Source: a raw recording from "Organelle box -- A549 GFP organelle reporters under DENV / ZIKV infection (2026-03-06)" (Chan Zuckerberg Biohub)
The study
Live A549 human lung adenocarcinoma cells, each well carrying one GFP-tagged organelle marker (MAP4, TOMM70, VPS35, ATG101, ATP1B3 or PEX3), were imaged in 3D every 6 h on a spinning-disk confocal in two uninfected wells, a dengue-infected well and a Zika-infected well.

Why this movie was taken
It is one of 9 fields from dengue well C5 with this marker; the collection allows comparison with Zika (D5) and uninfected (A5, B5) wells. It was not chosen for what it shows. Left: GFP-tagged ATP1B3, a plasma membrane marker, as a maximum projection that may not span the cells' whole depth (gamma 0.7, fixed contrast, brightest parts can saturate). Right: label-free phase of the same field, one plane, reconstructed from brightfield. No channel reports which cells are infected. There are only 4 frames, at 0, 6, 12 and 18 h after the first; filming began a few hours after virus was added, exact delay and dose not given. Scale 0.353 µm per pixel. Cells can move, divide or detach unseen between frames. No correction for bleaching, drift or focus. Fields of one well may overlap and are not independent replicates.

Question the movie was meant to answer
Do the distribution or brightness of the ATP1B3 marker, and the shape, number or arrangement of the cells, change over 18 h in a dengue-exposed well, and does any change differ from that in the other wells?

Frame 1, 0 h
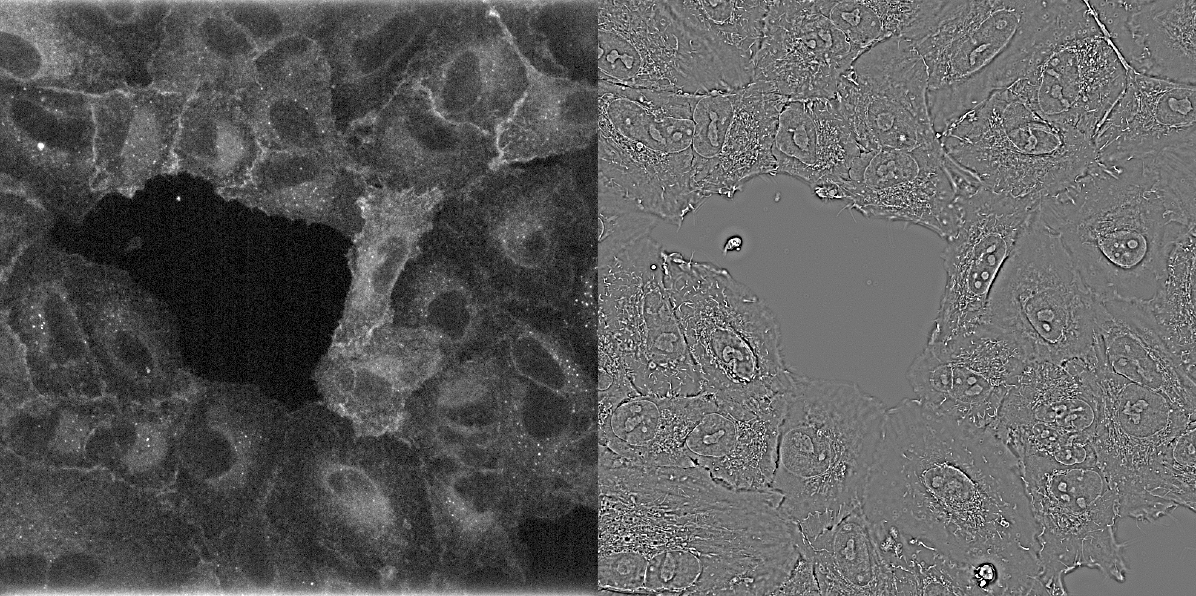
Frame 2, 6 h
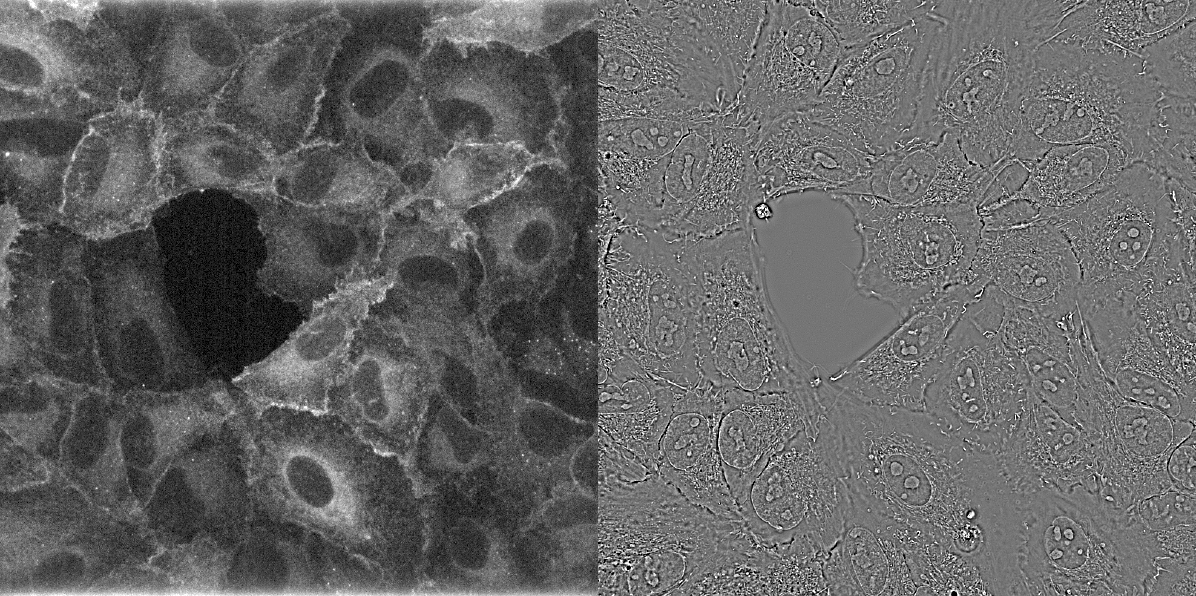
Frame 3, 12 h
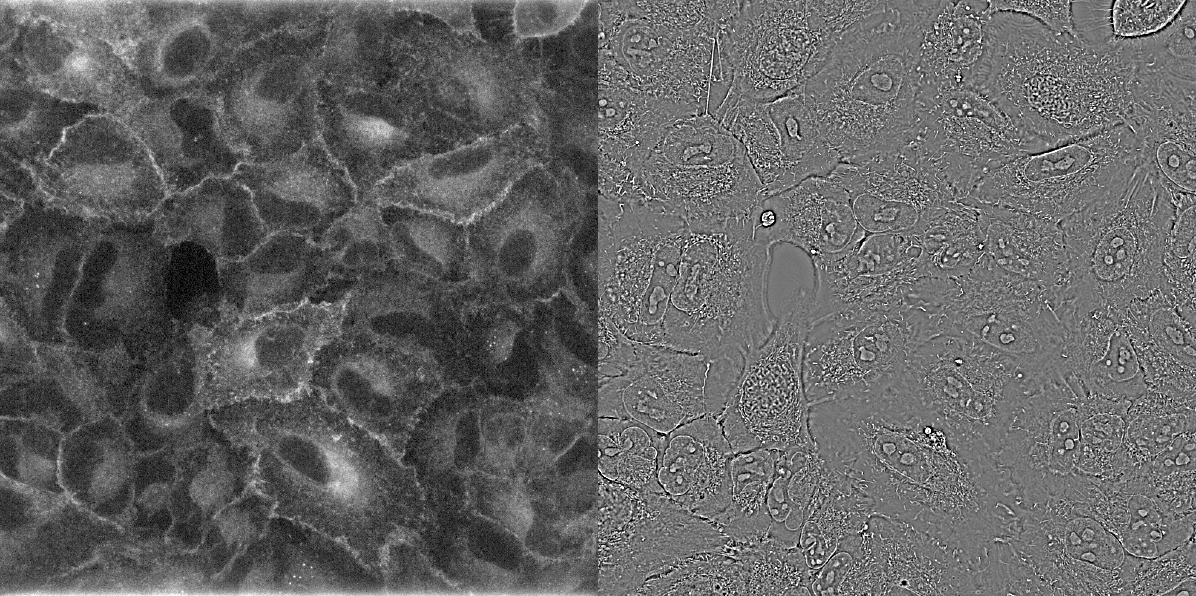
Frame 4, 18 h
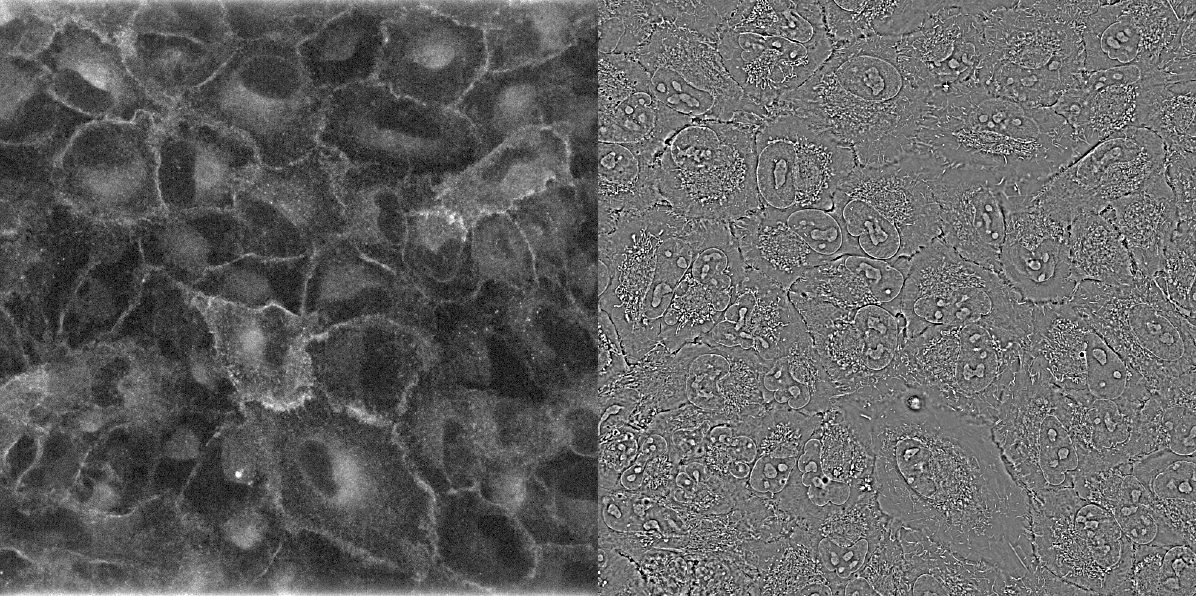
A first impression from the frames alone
Nuclei become crescent-shaped or deeply lobed around a rounded perinuclear mass. Frames show: notched nuclei are few at 0 h and make up about a third of nuclei by 18 h (by eye). They curve around a rounded, finely grained cytoplasmic mass, while nuclear outlines and nucleoli stay sharp. Known from other work: flaviviruses gather ER into perinuclear replication compartments. Inference: such a compartment may be pressing on the nucleus. Against a purely late viral cause, the bright neighbour beside the gap already has a lobed nucleus at 6 h. Crowding, a large Golgi or centrosome zone, or faulty mitosis remain open.

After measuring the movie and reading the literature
Nuclei become notched as dengue-exposed cell sheet crowds
In this one dengue-exposed field deeply notched or crescent nuclei rose from 1 of 29 to 15 of 45 over 18 hours, but uninfected wells had them too (10 of 89), a second dengue field had only 4 of 24, and nothing shows which cells were infected, so the cause is untested.

What could not be tested comes first: no channel marks infected cells, there is one well per virus, and phase is one plane. Cause is therefore inference.

The shape change in this field is real. At 0 h almost every nucleus is a smooth oval. By 18 h many are notched, bean-shaped, crescent or multilobed, usually with the concave side facing a granular cytoplasmic mass. I marked 408 nuclei in six movies, shuffled the crops and scored them; 22 of 24 hidden duplicates matched. Deep lobing went 1/29, 0/30, 5/32, 15/45 over the four frames; any notching 1/29, 1/30, 11/32, 30/45. It peaks at lower left (7/10 deep). I did not see the deep lobe reported in the bright neighbour at 6 h.

It is not specific to infection. Uninfected wells show the same shapes beside similar masses from the first frame: deep lobing 8/66 at 0 h and 10/89 at 18 h. This field began below the controls and ended above them (15/45 against 10/89, p=0.004). The second dengue field did not exceed them (4/24, p=0.49). Zika was borderline (7/25, p=0.055) and already 4/21 at 0 h. The tests treat cells as independent, so these p values are optimistic, and starting differences between fields are as large as the effect.

Crowding is a confounder. This field became the densest opened (7.1 to 10.4 nuclei per 0.01 mm2), and closer neighbours go with more lobing, though only weakly in uninfected cells alone (rho -0.15, p=0.06). Crowding does not explain everything: the main field exceeds controls in each of four neighbour-distance strata (stratified p=0.017 deep), the Zika field does too overall (p=0.048), but the second dengue field does not (p=0.26). The densest control had only 4/34 deep.

So the choice is close. I put ordinary A549 irregularity plus crowding at about 45% and a viral perinuclear compartment at about 40%, with a local clone or faulty mitosis at 10% and imaging plane or contrast at 5%. Contrast alone is unlikely because controls sharpened equally without more lobing. Perinuclear flavivirus compartments are established, and the Zika field shows nuclei bent round smooth masses, but the masses in the main movie look like those of uninfected cells.

The record reports nothing on this, and I found no paper on the data. Decisive next steps: blinded nuclear solidity in all 36 ATP1B3 fields and the other marker lines, matched for density, and NS3 or dsRNA with ER and Golgi stains at 18 h.

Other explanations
1. Perinuclear flavivirus compartment indenting the nucleus (about 40%). Needed tests first: infection marker, ER, dsRNA or NS3 staining cannot be run here. FOR: rise after 6 h; excess in every density stratum in main; both dengue fields pooled 19/69 against 10/89 deep at 18 h, p=0.012, stratified p=0.016; Zika stratified p=0.048 deep, 0.019 any; Zika nuclei bent around round smooth masses; such compartments are published. AGAINST: second dengue field alone 4/24, p=0.49, stratified p=0.26; Zika already 4/21 deep and 11/21 any at 0 h; dengue fields began with less lobing than controls (any 6/47 against 23/66, p=0.009), so field-to-field variation is as large as the claimed effect; pooled dengue result is carried by one field; masses in main resemble those of uninfected cells.
2. Faulty mitosis or local clone at lower left (about 10%). FOR: 7/10 deep in one patch. AGAINST: 20/35 with any notch elsewhere. No lineage tracking possible at 6 h spacing.
3. Focus, contrast or single-plane sectioning (about 5%). AGAINST: controls sharpen too without more lobing; plane height untestable.

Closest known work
Nearest opened: PMC10754076 (passages): flaviviruses concentrate ER into perinuclear main compartments of 50-300 µm2. Same: large juxtanuclear mass. Differs: mainly Zika, with ER and viral markers; returned passages do not score nuclear shape. Left as new: only a label-free count of notched A549 nuclei over time in a dengue-exposed well, without proof of cause.
PMC13517270 (passages): Zika compartment is a toroid next to the nucleus with the centrosome in its core, recruiting ER and Golgi; NS3 alone builds a similar one. Differs: Zika, SNB-19 and HEK293T cells; no nuclear shape measure in returned passages.
PMC10766649 (passages): SUN2 links nucleus and cytoskeleton in flavivirus replication; my nuclear-shape words gave no relevant passage.
Not opened, abstract openings only: PMC8699624, toroidal Zika viroplasm and microtubules; PMC13288479, Zika and West Nile replication vesicles cluster on one side of the nucleus, including in A549, the closest in cell type; PMC8534263, MDCK nuclei become lobed and indented on ZO-2 loss, also in isolated cells, so non-viral contact states alter nuclear shape.

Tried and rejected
No automatic nuclear solidity: phase outlines are broken and GFP shadows low in contrast, so shuffled manual scoring was used. Enlarged GFP-plus-phase comparisons and a close-up of the bright cell were blocked by the picture limit, so whether a GFP patch coincides with the mass is not measured. Density was handled by strata of mean distance to three nearest nuclei; dependence within one well per virus cannot be removed. Frames 2-3 of other movies were not scored. Other marker lines and the four unopened listed movies were not tested (opening limit reached).

